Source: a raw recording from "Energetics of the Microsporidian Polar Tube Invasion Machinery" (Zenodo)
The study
The paper concerns the energetics of the polar tube, the invasion machinery of microsporidia. In this archive, live spores of Anncaliia algerae are filmed in a polar tube firing (germination) assay in media containing 0, 0.5, 1, 2, 3 or 4% methylcellulose, a thickener that raises viscosity; 0% is the control.

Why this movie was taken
It is one of many single-spore clips collected so that spores can be compared across methylcellulose concentrations. This is spore 9 of the 0.5% condition. One greyscale channel of transmitted light (exact contrast method uncertain); there is no fluorescent marker, and brightness reflects refraction and focus. Single panel, 14.2 µm wide by 76.7 µm high, 0.0762 µm per pixel after 2x enlargement. 231 frames, 7.59 ms apart (about 132 per second), 0 to 1.74 s. Time 0 is only the clip start; the germination trigger, its timing and the temperature are unknown. The authors cropped the clip in space and time around one spore, so other spores or their tubes may be in view and objects may be cut by the edges. Frames were lightly smoothed and given a fixed contrast curve that boosts faint detail; material out of focus may be faint or invisible.

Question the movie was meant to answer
In 0.5% methylcellulose, does a spore in view fire its polar tube during the clip, and if so, when, how fast and along what path?

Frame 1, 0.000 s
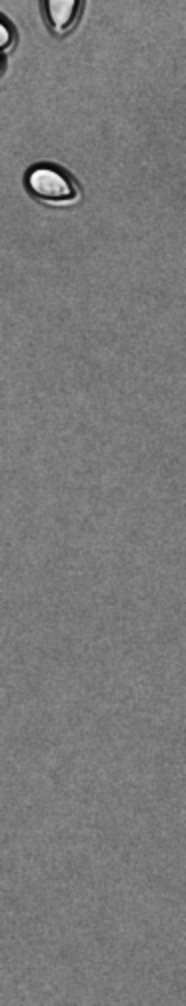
The spores here are dormant cells of *Anncaliia algerae*, a microsporidian parasite that must get its contents into a host cell to survive. From other work, a rigid wall of protein and chitin encloses the infectious sporoplasm, a posterior vacuole and a long polar tube coiled beneath the wall and anchored at the apex. On germination, pressure thought to build by osmotic water influx ruptures the thin apical wall. The tube then shoots out, probably by turning inside out, reaching many times the spore's length in about a second or less, and the sporoplasm travels through it. Methylcellulose thickens the medium and so raises drag on the tube; at 0.5% this clip tests how firing speed and extent hold up under a modest load.

At the start, the one whole spore in view appears unfired. It is about 4 µm long, and its interior is still strongly refractile inside a dark outline, as expected of a spore packed with dense contents. No tube leaves it or the partly cropped neighbours, and the medium ahead, including the close-up region, is empty, although an out-of-focus tube could be missed. Its narrower end may be the apex, but the coils are not resolved, and whether germination has already been triggered internally cannot be told.

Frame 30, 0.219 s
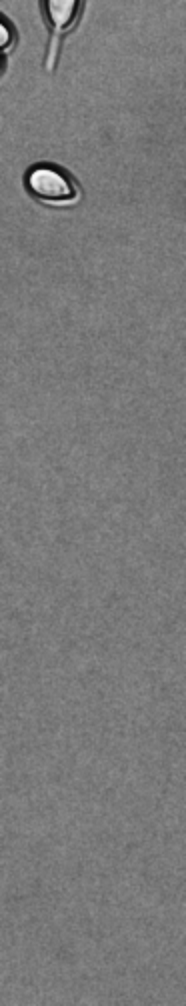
The partly cropped spore at the edge of the view, not the whole one, has germinated: its apical wall has given way and its polar tube is being driven out. No tube shows at 0.144 s. By 0.182 s a stub of about 1.3 µm projects from its narrow end, and by 0.219 s it is nearly 3 µm long, straight and only slightly off the spore's axis. That is roughly 40 µm/s, so breach probably came just after 0.144 s. Emergence here supports the narrow end as the apex.

The tube is probably everting, with new material passing through its lumen and turning outward at the tip, pushed by pressure inside the spore. The visible part of the spore stays refractile and keeps its outline, as expected if most of its contents, including the sporoplasm, have yet to leave. The whole spore nearby is unchanged, so sharing the medium has not synchronised their firing.

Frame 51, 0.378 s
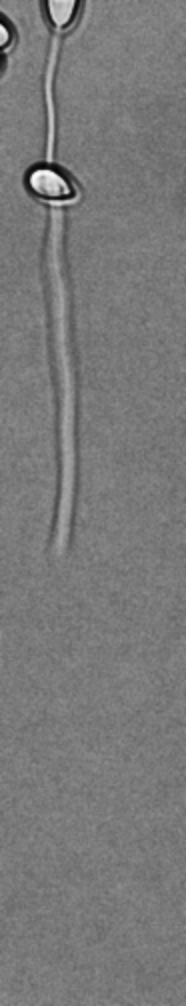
The fired spore is now extruding its polar tube much faster, so the roughly 40 µm/s noted earlier was only a slow opening phase. The projected length beyond the apex rises from about 3 µm at 0.219 s to 9 µm at 0.272 s and nearly 40 µm at 0.378 s. Tip speed climbs from about 80 to 350 µm/s, with no sign of slowing in 0.5% methylcellulose. Pressure may still be building, or resistance inside the spore may be falling as the coils pay out; the movie cannot separate these.

The shaft near the apex keeps almost the same gentle bends while the tip races ahead, which fits eversion adding wall at the tip. Farther out, the tube shifts sideways by about 1 µm and straightens, so it remains flexible. It crosses the whole spore without moving it and blurs beyond, so it probably passes at another depth rather than piercing it. That neighbour remains unfired, and the visible part of the firing spore is still refractile, with no sporoplasm exit seen.

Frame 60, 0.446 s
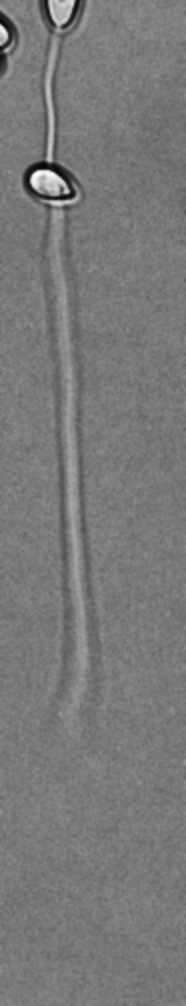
The polar tube is still extending, but its visible advance is slowing after the fast burst. Its projected length beyond the apex grows from about 40 to 54 µm; the tip continues at roughly 330 µm/s until 0.393 s, then falls to about 200 µm/s and to nearer 120 µm/s by the end. The spore may be losing driving pressure, or resistance may be rising as more tube wall has to slide through a longer lumen. The distal tube also fades and blurs, so tilting out of the focal plane could account for part of the slowdown.

The outer half of the tube sways by about 1 µm and its tip bends first one way, then the other, so the fresh tube is flexible. The shaft near the apex barely moves, again favouring growth at the tip over pushing the whole tube forward. The fired spore's interior is now changing too: from about 0.43 s a small dark zone appears where the view cuts the spore, on the side away from the apex, while the rest stays refractile. Dense contents, such as the tube coils, are probably leaving that part. No sporoplasm exit is seen, and the whole neighbour remains unfired.

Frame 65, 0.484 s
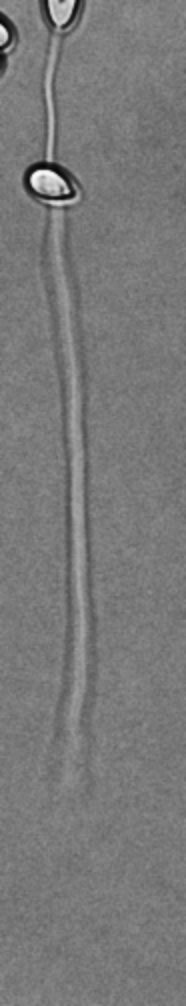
The polar tube is still extending, but the spore now drives it at a modest, fairly steady pace. Its visible reach beyond the apex grows from about 54 to 58 µm in 38 ms, or roughly 110 µm/s, close to the speed at the end of the last interval. The steep deceleration has therefore eased, though the tip is so faint that tilt out of focus could still hide some growth. One possibility is that the remaining driving pressure is now roughly balanced by friction inside the lengthening tube and drag from the medium.

The dark zone inside the fired spore deepens, while the unfired neighbour keeps its brightness, so refractile contents are probably giving way to a more watery space. This could be the posterior vacuole swelling; in *Edhazardia* it swells mainly after the tube is ejected (PMC10381864). The middle of the tube drifts sideways by about 0.4 µm, mostly by 0.461 s, and the distal bend becomes gentler, while the shaft near the apex stays still. Compression along the flexible tube or flow in the medium could cause this drift. No sporoplasm is recognizable in the tube.

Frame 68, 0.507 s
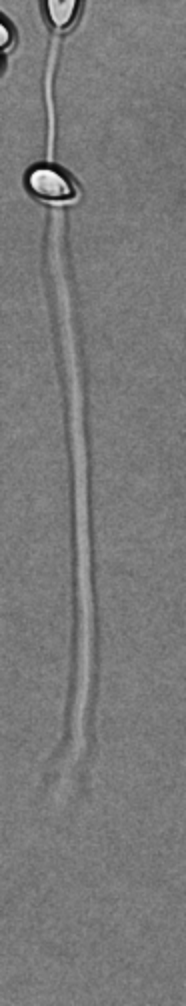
The fired spore is still lengthening its polar tube, but more slowly. The visible reach beyond the apex grows by only about 1 to 1.5 µm in 23 ms, to roughly 59 µm, which is about 40 to 60 µm/s, or near half the previous pace. The steady pace I suggested in the last note has therefore not held. Fading pressure, or rising friction in the long tube, would explain the decline, but the blurred tip makes the speed uncertain and could hide growth in depth.

The tube's middle and outer parts drift sideways by another 0.3 to 0.5 µm while the extreme tip turns the opposite way, making a sharper bend a few micrometres behind it. Probably newly everted, flexible wall is deflecting there against drag as the older shaft straightens, though flow could contribute. The shaft near the apex stays still. The dark zone in the fired spore spreads slightly farther toward the apex, so contents are still being displaced inside, although no sporoplasm is recognizable in the tube. The whole neighbour is still unfired.

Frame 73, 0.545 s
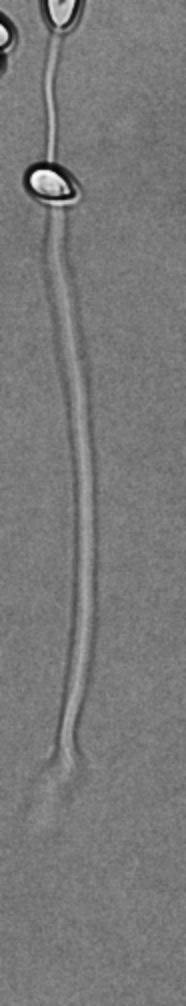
The fired spore is still lengthening its polar tube, though slowly. The faint tip's reach beyond the apex grows by about 2 µm in 38 ms, to roughly 61 µm. That is about 50 µm/s, similar to the last interval, so extension is continuing at a low rate. The true speed may be higher, because beyond a sharp bend near its end the tube blurs abruptly and is probably turning out of the focal plane.

The outer shaft swings sideways by about 1 µm, mostly between 0.514 and 0.530 s, while the middle drifts about 0.3 µm the opposite way. The tube is thus bowing, and the straightening I described last time has not continued. The outer shaft also sharpens, so it is shifting in depth too. Axial compression, as new wall everts against drag at the tip, could cause this, but flow remains possible. The flared end looks like defocus rather than emerging sporoplasm. Inside the fired spore the dark zone keeps advancing toward the apex, as expected if the spore is still giving up contents; its whole neighbour stays bright and unfired.

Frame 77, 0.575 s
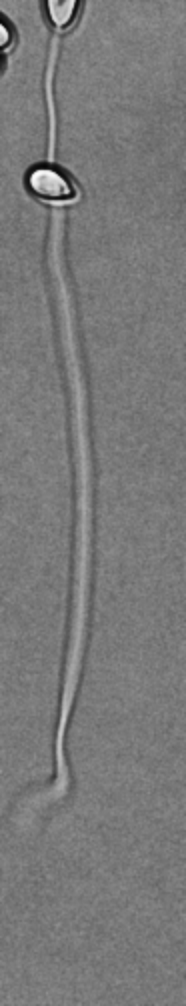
The fired spore may still be adding a little polar tube, but its reach from the apex has nearly stalled at about 61 µm. Over 30 ms the faint end swings sideways by roughly 1.5 µm without advancing clearly. The bend behind it meanwhile moves outward by about 1.5 µm and sharpens, so the last few micrometres now lie more across the shaft. Slow eversion against drag could be buckling this young, flexible wall. Twisting or flow could also swing it, and defocus prevents a reliable estimate of total length.

Just behind the bend, the tube shifts about 0.5 µm and resolves into a thin, bright line, particularly from 0.567 s. It is probably rising or sinking into focus rather than constricting, which supports reading the earlier flare as defocus. The basal shaft barely moves, so the motion is confined to the outer tube. Although reach has stalled, the dark zone in the fired spore goes on spreading, so contents are still shifting inside, perhaps toward the tube. No sporoplasm is recognizable outside, and the neighbour is unchanged.

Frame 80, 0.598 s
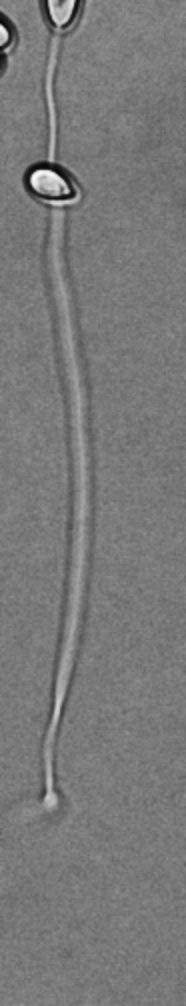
The fired spore's outer polar tube is still being rearranged, with no clear gain in reach. Its bend moves about 1 µm outward and 0.8 µm sideways in 23 ms, while the blurred stretch beyond fades and stops advancing. The bend condenses into a compact, bright spot about 1 µm across, roughly 59 µm from the apex. Most likely the tube turns steeply there and is seen nearly end-on, with the rest dipping out of focus, so eversion could be continuing in depth. The fading trace beyond the spot favours this over a true tip or a first bead of emerging sporoplasm, though neither is excluded.

The last few micrometres behind the spot straighten, and a gentle kink forms farther back, while the middle shaft drifts only slightly and the basal shaft stays still. Compression from slow eversion or flow could bend this flexible end. The fired spore's interior keeps darkening from the side away from the apex while its whole, unfired neighbour does not, which suggests continued loss of dense contents.

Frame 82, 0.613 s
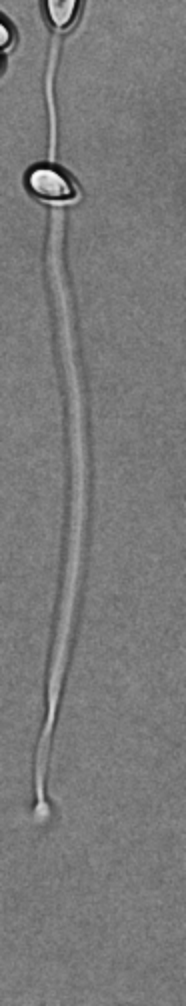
The outer third of the fired spore's polar tube is still bending, but there is no clear evidence that it is lengthening. The compact spot moves about 0.6 µm outward and 0.7 µm sideways in 15 ms, to nearly 60 µm from the apex. The shaft behind it shifts about 0.5 µm the same way, the middle only 0.2 to 0.3 µm, and the basal shaft hardly at all. This graded swing fits a flexible tube held at the spore, whether slow eversion compressing it or flow moves it.

The stretch between the kink and the spot softens midway while its two ends stay sharper, so it is probably arching out of focus there rather than widening. The trace beyond the spot is now very faint. A steep turn in depth remains the better reading, but that fading weakens its main support, and a true tip is harder to exclude. The spot does not swell as escaping sporoplasm might. The dark zone in the fired spore now reaches about 0.5 µm in from the cut edge, and its whole neighbour remains bright and unfired.

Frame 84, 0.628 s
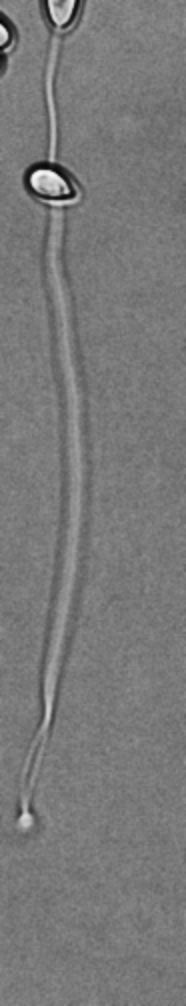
The outer polar tube of the fired spore is still swinging and bowing in depth, with no clear proof of further eversion. The compact spot moves about 1.2 µm sideways and 0.8 µm outward in 15 ms, to roughly 60 µm from the apex. The kink behind it also shifts outward by about 1 µm, so the stretch between them stays near 7.7 µm long. Slow eversion, or flattening of a tilted stretch of tube, could carry both outward.

That stretch now resolves into two parallel lines around a dark centre, rejoining at the kink and near the spot. Most likely a single tube crosses the focal plane at the kink and bows to the other side, since defocus can invert its contrast. This supports the arching I suggested before, though a hairpin fold is not excluded. Almost nothing is visible beyond the spot, so a true tip is now about as plausible as a steep turn. The spot does not grow steadily, giving no sign of sporoplasm release, and the whole neighbour remains unfired.

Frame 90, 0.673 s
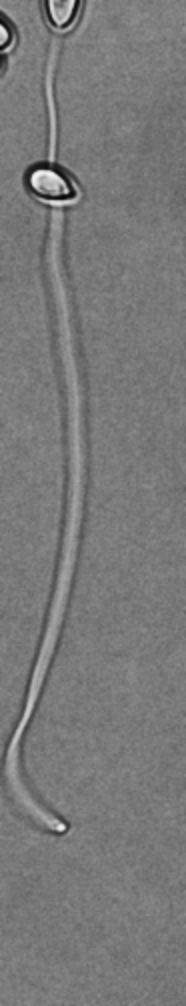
The outer polar tube of the fired spore swings back into view as a hook, showing that the compact spot was most likely a steep turn with several micrometres of tube beyond it. That answers the doubt in my last note, and the paired lines, now a single shaft, also argue against a hairpin fold.

The spot drifts sideways about 1.4 µm by 0.643 s; a blurred stretch then sweeps the opposite way, its end moving roughly 2 to 3 µm per frame until 0.658 s. That outpaces the recent slow extension, so the tube is probably rotating into the focal plane rather than growing. From about 0.64 s the unfired spores also begin to change appearance, so the focus of the whole field is shifting and helps decide which stretch looks sharp. By 0.673 s the hook opens slightly, about 6 to 7 µm long, with a sharp, bright end. Slow eversion against drag could drive this whipping, though elastic recoil, twist or flow could too.

Reach stays near 60 µm, but hidden depth means it understates tube length. The bright end does not swell like emerging sporoplasm. The basal shaft is still. The dark zone in the fired spore, already established before this focus shift, persists.

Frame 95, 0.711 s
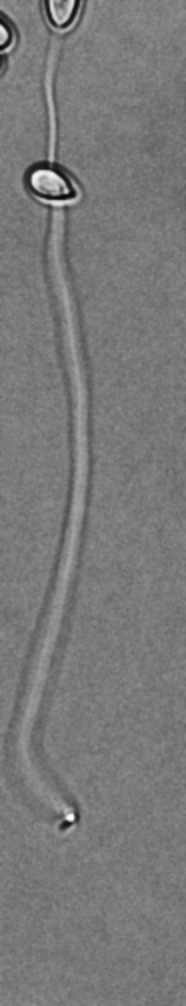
The fired spore's outer polar tube is probably starting a new sharp turn at its far end; its reach shows no gain. The bright end moves about 0.8 µm back toward the apex and 0.6 µm sideways over 38 ms, and the bend behind it shifts the same way. The sharp stretch just behind that bend blurs by about 0.688 s while the end stays crisp. The unfired spores change appearance over the same frames, so this blur is at least partly a shift of focus across the whole field and is weak evidence that the tube itself is tilting. The focal plane is simply coming to lie near the far end of the hook.

From 0.681 s, a dark lobe forms beside the bright end and lengthens to about 1 µm by 0.711 s, pointing across the hook. Most likely the tube passes through focus there and its contrast inverts, whether through slow eversion around a new turn, rotation of existing tube or the focus shift. Emerging sporoplasm is not excluded, but the bright end does not swell. The middle shaft drifts only about 0.3 µm, the basal shaft stays still and the whole neighbour remains unfired.

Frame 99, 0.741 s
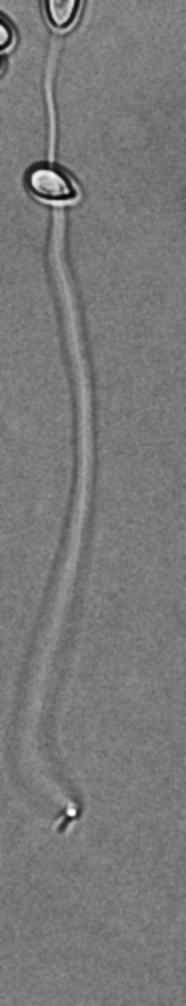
The fired spore's tube now clearly continues past the bright end as a short, straight segment, so that end is most likely a steep turn, as I suspected, and not the tip. The dark lobe lengthens from about 1.3 to 1.8 µm over 30 ms. It stays narrow and gains paired bright flanks, as expected of tube on the other side of focus. A releasing sporoplasm should instead round up and swell.

The segment's far end moves little while the turn retreats about 0.4 µm toward the apex. The added length is therefore mostly movement of the turn, or existing tube coming into view, and clear eversion is not shown here.

Behind the turn, the outer third blurs and widens, and the blur spreads toward the middle shaft, which drifts about 0.3 µm. The unfired spores are changing focus in step, so this blur does not by itself show that the flexible tube is arching. The basal shaft stays in place. The fired spore's interior remains darkened, and its neighbour has not fired.

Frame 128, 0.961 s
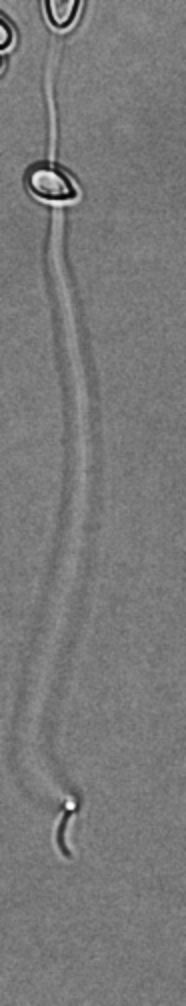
The fired spore is most likely still everting its polar tube, slowly. The segment beyond the steep turn grows from about 1.7 to 4.3 µm in 220 ms. Its end advances about 2 µm, near 9 µm/s with a small jump around 0.85 s, and brings total reach to roughly 62 µm. The turn retreats about 0.5 µm toward the apex, so most of the gain is at the far end. This fits new wall being added at the tip better than the rotation I left open, though some tilting into view remains possible.

The segment curves gently as it lengthens and stays evenly sharp to a blunt end, so that end is probably the true tip, perhaps guided along the glass. Behind the turn, blur spreads through the middle shaft with little sideways motion. The unfired spores defocus in step until about 0.93 s, so a focus shift of the whole field explains much of this, and lifting of the shaft is not shown. The tip does not swell, so no sporoplasm release is seen. Away from its bright margin, the fired spore's interior is now much darker than its unfired neighbour's, so it has probably lost much of its dense content to the tube.

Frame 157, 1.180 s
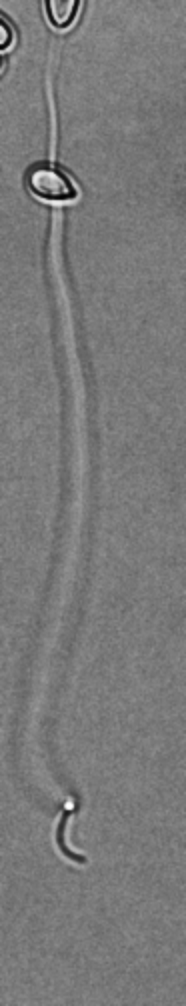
The fired spore is still everting its polar tube at the far end, only slightly more slowly than before. The tip advances about 1.2 µm in 220 ms, bringing the segment beyond the steep turn to roughly 5 µm. That is about 5 to 6 µm/s, easing to nearer 4 µm/s after 1.142 s but never stopping. Driving pressure may be low, or friction along the long lumen nearly limiting; this low speed alone makes viscous drag on the tip an unlikely brake.

The turn and the older part of the segment barely move while the end extends sideways, tightening the curve into a J. Fixed older wall with growth only at the end strengthens the case that this is the true tip. The segment is probably held at the glass or another surface, which might also steer it, although the surface is not visible. A J-shaped hook is also described at the tip of extruded *A. algerae* tubes (PMC10468886), so some of the curve may be built in.

Because the new wall runs mostly sideways, reach from the apex gains only about 0.4 µm. The tip does not swell, so no sporoplasm release is seen, and the whole neighbour remains unfired.

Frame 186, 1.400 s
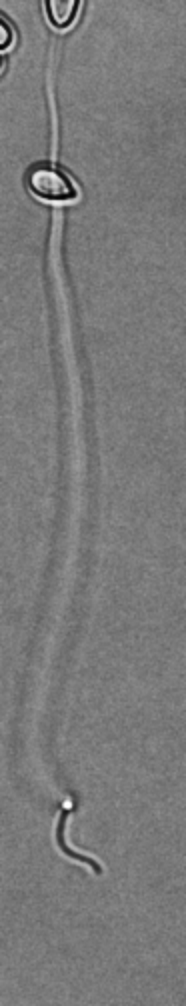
The fired spore continues its slow eversion without a real pause. The segment beyond the steep turn lengthens by about 1.5 µm in 220 ms, to roughly 6.5 µm. This averages near 7 µm/s but comes unevenly: about 0.5 µm is added by 1.218 s, then growth creeps at about 4 µm/s until a similar step between 1.324 and 1.362 s. Within each step the tip moves at about 14 µm/s. Stick-slip friction as wall slides through the lumen is one possible cause.

The tip darkens and thickens slightly before that second step, then veers back toward the original direction of firing, turning the J into an S. The older curve holds its shape and place, again favouring growth at the tip. The reversed bend argues against a single built-in curvature; uneven eversion or surface contact could redirect the tip instead.

Reach rises by about 0.8 µm, to around 63 µm. The small thickening does not persist as a swelling, so no sporoplasm release is seen, and the whole neighbour remains unfired.

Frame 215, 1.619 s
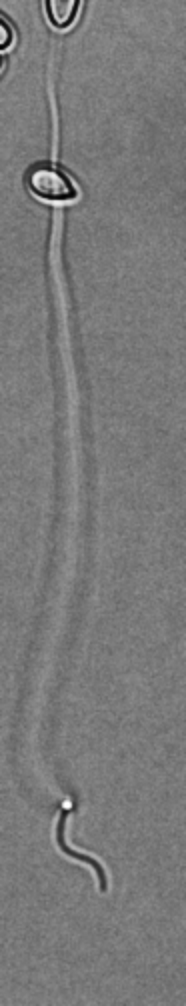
The fired spore keeps everting its polar tube at the far end, at the same average creep as in the last interval. The segment beyond the steep turn gains about 1.4 µm in 220 ms, roughly 6 to 7 µm/s, reaching about 8 µm. Growth is again uneven: near 9 µm/s from 1.437 to 1.513 s, perhaps 3 µm/s until 1.581 s, then faster again. That fits intermittent friction, though the slow phase is only a few tenths of a micrometre.

The turn and older curve stay in place while the new tip swings almost parallel to the original firing direction, completing the S. If wall is still everting there, it must be sliding through the whole lumen, sharp turn included, so neither appears blocked. At this scale inertia is negligible, so some driving force must remain, probably residual pressure or stored elastic stress.

Reach rises to roughly 64 to 65 µm. The blunt tip does not swell, so no sporoplasm release is seen, and the whole neighbour remains unfired.

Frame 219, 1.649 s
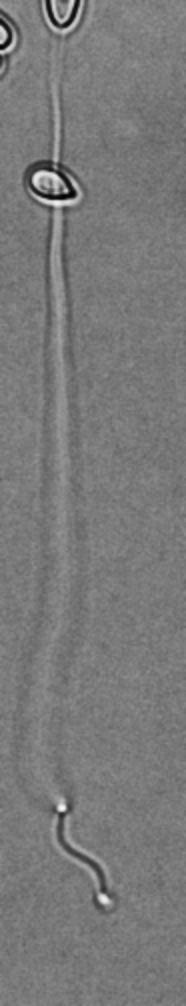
The slow creep gives way to an abrupt change at the far end, where the fired spore's tube may be starting to release material. By 1.634 s a small bright spot appears just beyond the previously blunt tip. It has an uneven edge and a dark speck beside it at 1.642 s, then becomes an oblong bright body about 1 µm long by 1.649 s. The outer edge advances at roughly 45 µm/s, several times the recent eversion rate. Fluid or the leading part of the sporoplasm may be leaving a now open end, but a steep turn in depth made a similar bright spot earlier and remains an alternative.

In the same frames the distal segment loses about a quarter of its contrast along its length, while the unfired spores keep their focus. Its dense filling, perhaps unextended tube material, may be moving out, though slight lifting of the segment could also do this. The whole tube straightens: the middle shaft moves about 1 µm sideways, the S relaxes, and even the basal shaft shifts slightly. This wider response suggests a change in internal pressure or axial tension, perhaps from completed eversion or cargo moving through, although no cargo is resolved in the lumen. The whole neighbour remains unfired.

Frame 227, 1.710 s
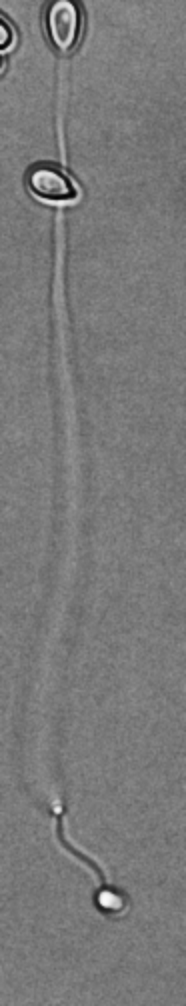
The fired spore is now most likely delivering its sporoplasm. The bright body at the tip grows from about 1 µm to over 2 µm long and gains a dark rim, shifting from oval at 1.672 s to a pear with a narrow neck by 1.679 s, then a broader, bean-like form. Such soft reshaping fits a membrane-bound cell squeezed through the tube and relaxing outside it, and makes the alternative of another steep turn unlikely. Emergence therefore began near 1.63 s, about 1.5 s after the apex opened.

From about 1.672 s the fired spore's shell moves toward the tip, roughly 1.7 µm by 1.710 s, while the middle shaft bows sideways and the distal turn hardly moves. The tube probably shortens, or bows in depth, as pressure or tension falls, drawing the shell toward the held distal end. In *A. algerae* the tube shortens rapidly once the sporoplasm is released (PMC10468886), but out-of-focus bowing prevents measuring it here. The shell keeps a bright margin around the interior that darkened during firing, which fits a spore that has already given up much of its content, though complete emptying cannot be claimed. The whole neighbour remains unfired.

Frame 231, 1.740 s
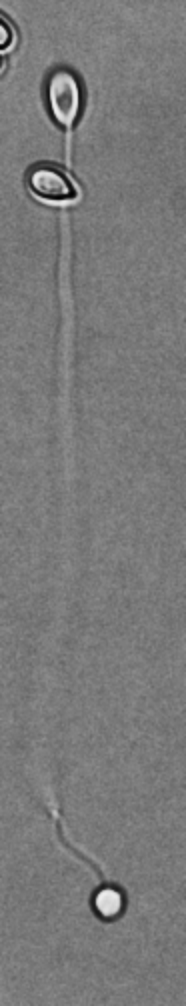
The polar tube is now most likely recoiling as the sporoplasm finishes emerging. The fired spore's shell is pulled about 5.6 µm toward the far end in 30 ms, bringing it fully into view. Its speed peaks above 300 µm/s around 1.72 s, then falls to about 120 µm/s. The distal turn stays nearly fixed while the middle shaft straightens rather than bowing more. That favours true shortening, around 9% of the apex-to-turn span, over the sideways buckling I left open, though hidden bowing in depth is not excluded. With inertia negligible, something must be pulling: probably elastic tube wall relaxing as pressure and cargo leave, perhaps after the shell breaks free of the glass.

The sporoplasm rounds from a bean into a sphere about 2.6 µm across by 1.732 s and then hardly grows, as expected of a membrane-bound cell now largely outside. The distal tube abruptly loses about 40% of its remaining contrast at 1.725 s, as the body swells, while the unfired spores stay in the same focus. This fits the last dense cargo leaving the lumen, although its width, near the resolution limit, shows no measurable thinning. The shell, now whole, has a dark middle inside a bright margin, consistent with a largely emptied spore. The whole neighbour never fires or moves.

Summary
Microsporidian spores infect by using internal pressure, thought to be osmotic, to fire a coiled polar tube, probably by eversion, and send the sporoplasm through it. Here the partly cropped spore's apex opened just after 0.144 s. The tube emerged at about 40 µm/s, sped up to about 350 µm/s by 0.378 s, then slowed, reaching about 61 µm by 0.545 s. From about 0.43 s a dark zone spread through the fired spore's interior from the side away from the apex. The unfired spores stayed constant until 0.64 s, so this is a real internal change, probably dense contents leaving or the posterior vacuole swelling. The flexible outer tube then swung in and out of focus. From about 0.74 to 1.62 s its far end probably kept everting beyond a steep turn, at roughly 5–9 µm/s, reaching 64–65 µm along an S-shaped path. Near 1.63 s the tube straightened, the distal tube lost contrast and a bright body emerged at the tip, rounding by 1.732 s into a sphere about 2.6 µm across, most likely the sporoplasm. From 1.672 s the shell was pulled toward the far end.

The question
Yes: one spore fires in 0.5% methylcellulose, and the movie answers the question clearly on timing and in-plane path but only partly on speed and length. The frames from 0.144 to 0.219 s bracket the start, those to 0.446 s show the fast burst and its slowing, and 0.741–1.619 s show the slow extension. The tube runs nearly straight across the unfired neighbour, probably at another depth, then turns steeply and ends in an S. Sporoplasm release is shown from 1.634 to 1.740 s. Defocus makes speeds after about 0.4 s, and total length, lower-bound estimates. The focus of the whole field also shifts between about 0.64 and 0.93 s, so blurring of the tube then is not proof that it moved in depth. One spore cannot show an effect of methylcellulose.

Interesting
1. *Slow final extension.* About 6 µm of tube is added beyond the turn over roughly 0.9 s, without a real pause but in small steps, and the body emerges as this ends. Other work describes a static phase between elongation and cargo release (PMC10381864); here that phase is a slow creep. Cargo exit may have to wait for complete eversion, with friction in the lumen limiting the last stretch. Moderately sure. Test by labelling tube and sporoplasm and imaging in 3D across viscosities.

2. *Early clearing of the spore.* The interior starts to darken about 1.2 s before the sporoplasm appears, which suggests that much of the content enters the tube well before release. The darkening is certain; what fills the space is a guess. Test by labelling the vacuole and the nuclei.

3. *Recoil with delivery.* The shell moves about 7 µm in all toward a nearly fixed distal turn, peaking above 300 µm/s, as the distal tube fades. Another 0.5% spore (spore 1) is also pulled along as its sporoplasm emerges. The movement is certain; elastic shortening of the tube is likely, and bowing in depth is not excluded. Test with volumetric imaging of marks along the tube, and by stretching isolated tubes to measure their stiffness.

4. *Fixed turn, wandering tip.* The turn and older curve hold their place while the tip reverses direction. This supports growth at the tip, perhaps with adhesion to the glass. The adhesion is a guess. Test by comparing coated, non-stick and surface-free conditions.

